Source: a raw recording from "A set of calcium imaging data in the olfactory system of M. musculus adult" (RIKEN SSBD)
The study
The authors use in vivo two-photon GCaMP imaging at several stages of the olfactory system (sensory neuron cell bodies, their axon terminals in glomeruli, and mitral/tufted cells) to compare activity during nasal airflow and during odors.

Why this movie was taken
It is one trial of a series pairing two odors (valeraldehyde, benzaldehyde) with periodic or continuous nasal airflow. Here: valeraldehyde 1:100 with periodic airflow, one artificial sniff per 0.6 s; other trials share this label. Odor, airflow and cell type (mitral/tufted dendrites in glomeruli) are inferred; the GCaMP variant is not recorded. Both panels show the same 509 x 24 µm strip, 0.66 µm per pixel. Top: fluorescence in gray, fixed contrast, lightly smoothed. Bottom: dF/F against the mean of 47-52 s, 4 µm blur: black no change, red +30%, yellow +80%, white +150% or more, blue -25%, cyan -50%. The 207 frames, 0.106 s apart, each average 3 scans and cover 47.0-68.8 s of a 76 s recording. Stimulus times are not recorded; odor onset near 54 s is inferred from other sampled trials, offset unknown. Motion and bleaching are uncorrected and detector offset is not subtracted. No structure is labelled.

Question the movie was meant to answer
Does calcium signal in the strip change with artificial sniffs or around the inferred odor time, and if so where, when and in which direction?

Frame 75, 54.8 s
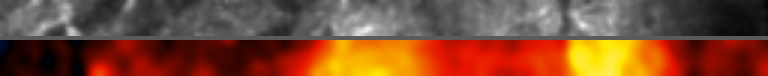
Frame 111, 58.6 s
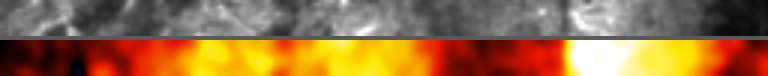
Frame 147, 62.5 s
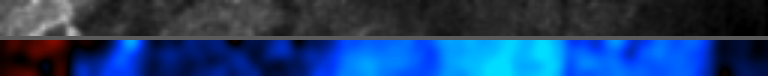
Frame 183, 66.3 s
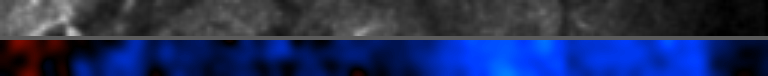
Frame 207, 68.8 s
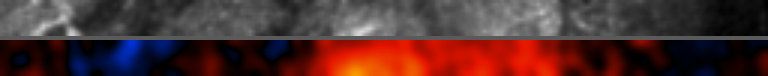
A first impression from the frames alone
Sniff responses overshoot after the odor in a patch that was just depressed. Seen: this patch was depressed at 61.3-62.6 s. By 66-69 s it peaks at about 60-75% above its mean, against 20-25% before the odor, and is still large in the last frame, while its neighbours only regain their baseline swing or less. The notes report the same in a second valeraldehyde trial and a benzaldehyde periodic trial, but not with continuous airflow. Inference: the gain of the airflow response has been raised in one glomerulus, through disinhibition, facilitated release or rebound excitability. Residual odor sampled only during each sniff remains an alternative. A change from suppression to potentiation within about 3 s, confined to one territory, is the least expected event here.

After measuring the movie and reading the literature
Sniff responses overshoot after odor ends
After a six-second smell ends, one patch of a mouse's olfactory bulb goes quiet for about two seconds and then responds to each artificial sniff about 1.7 times more strongly than before, but a trace of leftover smell has not been ruled out.

Cause first: untested. No odor sensor, flow trace, air-only valve trial or terminal imaging accompanies these movies, all apparently from one animal. What follows separates what is seen from what is inferred.

Seen. Mitral and tufted dendrites in this strip pulse with each clean-air sniff. A six-second odor excites them and ends near 60.7 s; in a mid-strip patch (C) the signal then falls below its earlier trough and sniff responses nearly vanish for about two seconds. They return, pass baseline by about 63.5 s and plateau. In the main movie single-cycle amplitude goes from 0.197 +/- 0.008 to 0.30-0.33. Across all four periodic trials, two per odor, 24 of 24 late cycles exceed every one of the twelve pre-odor cycles of the same trial, in both the colour and grey panels, with ratios of 1.64-1.82. With continuous airflow, 0 of 12 do in this patch. Scan averaging and a fixed dF/F denominator act equally before and after; motion, saturation and display do not explain it.

The first reader's 'one territory' is too strong. The neighbour D also overshoots in three of four trials, more weakly, and was depressed more deeply. Suppression depth alone therefore does not predict the overshoot.

Inferred: a real increase of the airflow response, about 55%. Odor makes C respond 60-77 ms earlier in the sniff, while the enlarged later responses are timed like air or slightly later. In three of four trials they are described by about 1.6-2.4 times the air response with little or no odor component. Area E, the strongest valeraldehyde responder, gains little after valeraldehyde. The sequence of silence, growth and plateau is unlike washout.

Measurements against this are substantial. With pre-odor swing held constant, columns that responded more to odor gained more (partial r 0.50 and 0.62). In Bz50 a mixture of nearly ordinary air response and up to 34% of the odor response fits as well. Area E rises slowly and late after benzaldehyde, as residual odor might. Amplitude and mean rise together, so a nonlinear indicator could enlarge the effect; at matched mean about two thirds of 36 overlapping windows still exceed baseline, which is moderate evidence only. Leftover odor remains at about 25%, altered flow about 10%, although area B staying at or below baseline argues against uniformly stronger flow.

The record has no paper text, and the likely source, Iwata et al. 2017, could not be read and may plot these traces. The nearest opened paper reports juxtaglomerular OFF responses; another reports habituation of opposite sign. What is left as new is the lasting enlargement of clean-air sniff responses. A remembered 'odor afterimage' paper was unreachable. Air-only valve switching and terminal imaging would decide.

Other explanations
(a) Residual odor sampled each sniff, alone or added: about 25%. For: partial correlation of gain with odor response 0.50/0.62; Bz50 mixture fit; raised mean; E in benzaldehyde rises slowly with later phase. Against: silence for about 2 s, then growth to a plateau rather than decay; late phase not odor-like; E barely gains after valeraldehyde; C has no comparable tonic rise in continuous flow (+0.04, -0.01). Caveats: weak odor may act later in the sniff; continuous flow may clear it faster.
(b) Altered airflow or pressure after the odor valve closes: about 10%. Against: B stays at or below baseline (0.64-0.97) while C rises, cadence unchanged. Untestable without a flow trace.
(c) Supralinear GCaMP on a raised mean with no real gain change: about 8%. Matched-mean cycles argue against it only moderately.
(d) Motion, focus, bleaching, display or averaging: under 2%.
(e) Release from slow adaptation to the long periodic airflow during the odor interval: not excluded, and a form of the gain explanation. Against: D has the largest air response yet gains less.

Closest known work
Nearest opened: PMC3578271 (passages), juxtaglomerular OFF responses (2% of 91 responding glomerular regions) and inhibited responses. Same: calcium changes tied to odor offset. Left as new: a lasting (at least about 4 s) increase in the per-sniff clean-air response, after a depression, in the same patch for two odors.
PMC7378796 (passages opened): sniff-locked M/T and OSN calcium, including without odor. Same baseline phenomenon; the passages read do not report post-odor gain.
PMC4585128 (passages opened): 30 s odor reduces later odor responses for minutes, attributed to OSN adaptation. Opposite sign, tested with odor rather than air.
PMC5719977 (opened by keyword; abstract): mitral cells adapt to background odors; keywords found nothing on rebound.
PMC3027679, PMC5179112 (listing openings only): nasal flow and respiration shape bulb responses.
Patterson, Lagier & Carleton 2013 'odor afterimage' (PNAS), a lead from memory: not found by title, and the id tried was not in the open collection. It could be the nearest precedent.

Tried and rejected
Motion, duplicate frames, saturation, colour scale: rejected; grey panel agrees. Phase with an assumed exact 0.600 s period drifted over 15-20 s; redone with fitted periods of 0.5983-0.5987 s, though +/-0.5 ms still shifts the mixture weights. My first statement that the effect is set by neither odor response nor undershoot is withdrawn: partial r with odor is 0.50/0.62, and the proportional gain follows undershoot within valeraldehyde (r=-0.65; -0.24 for benzaldehyde). My D ratio of 1.19 in Val55 is not robust: 0.99 cycle by cycle. The E mixture fit in benzaldehyde is ill-conditioned and unused. The small ValCon52 rhythm ratios (up to 2.5 in B and D) are noise on near-zero baselines. 'Still growing at the last frame': rejected; C plateaus from about 65.7 s. Data past 68.8 s unavailable; two last searches refused, quota spent.

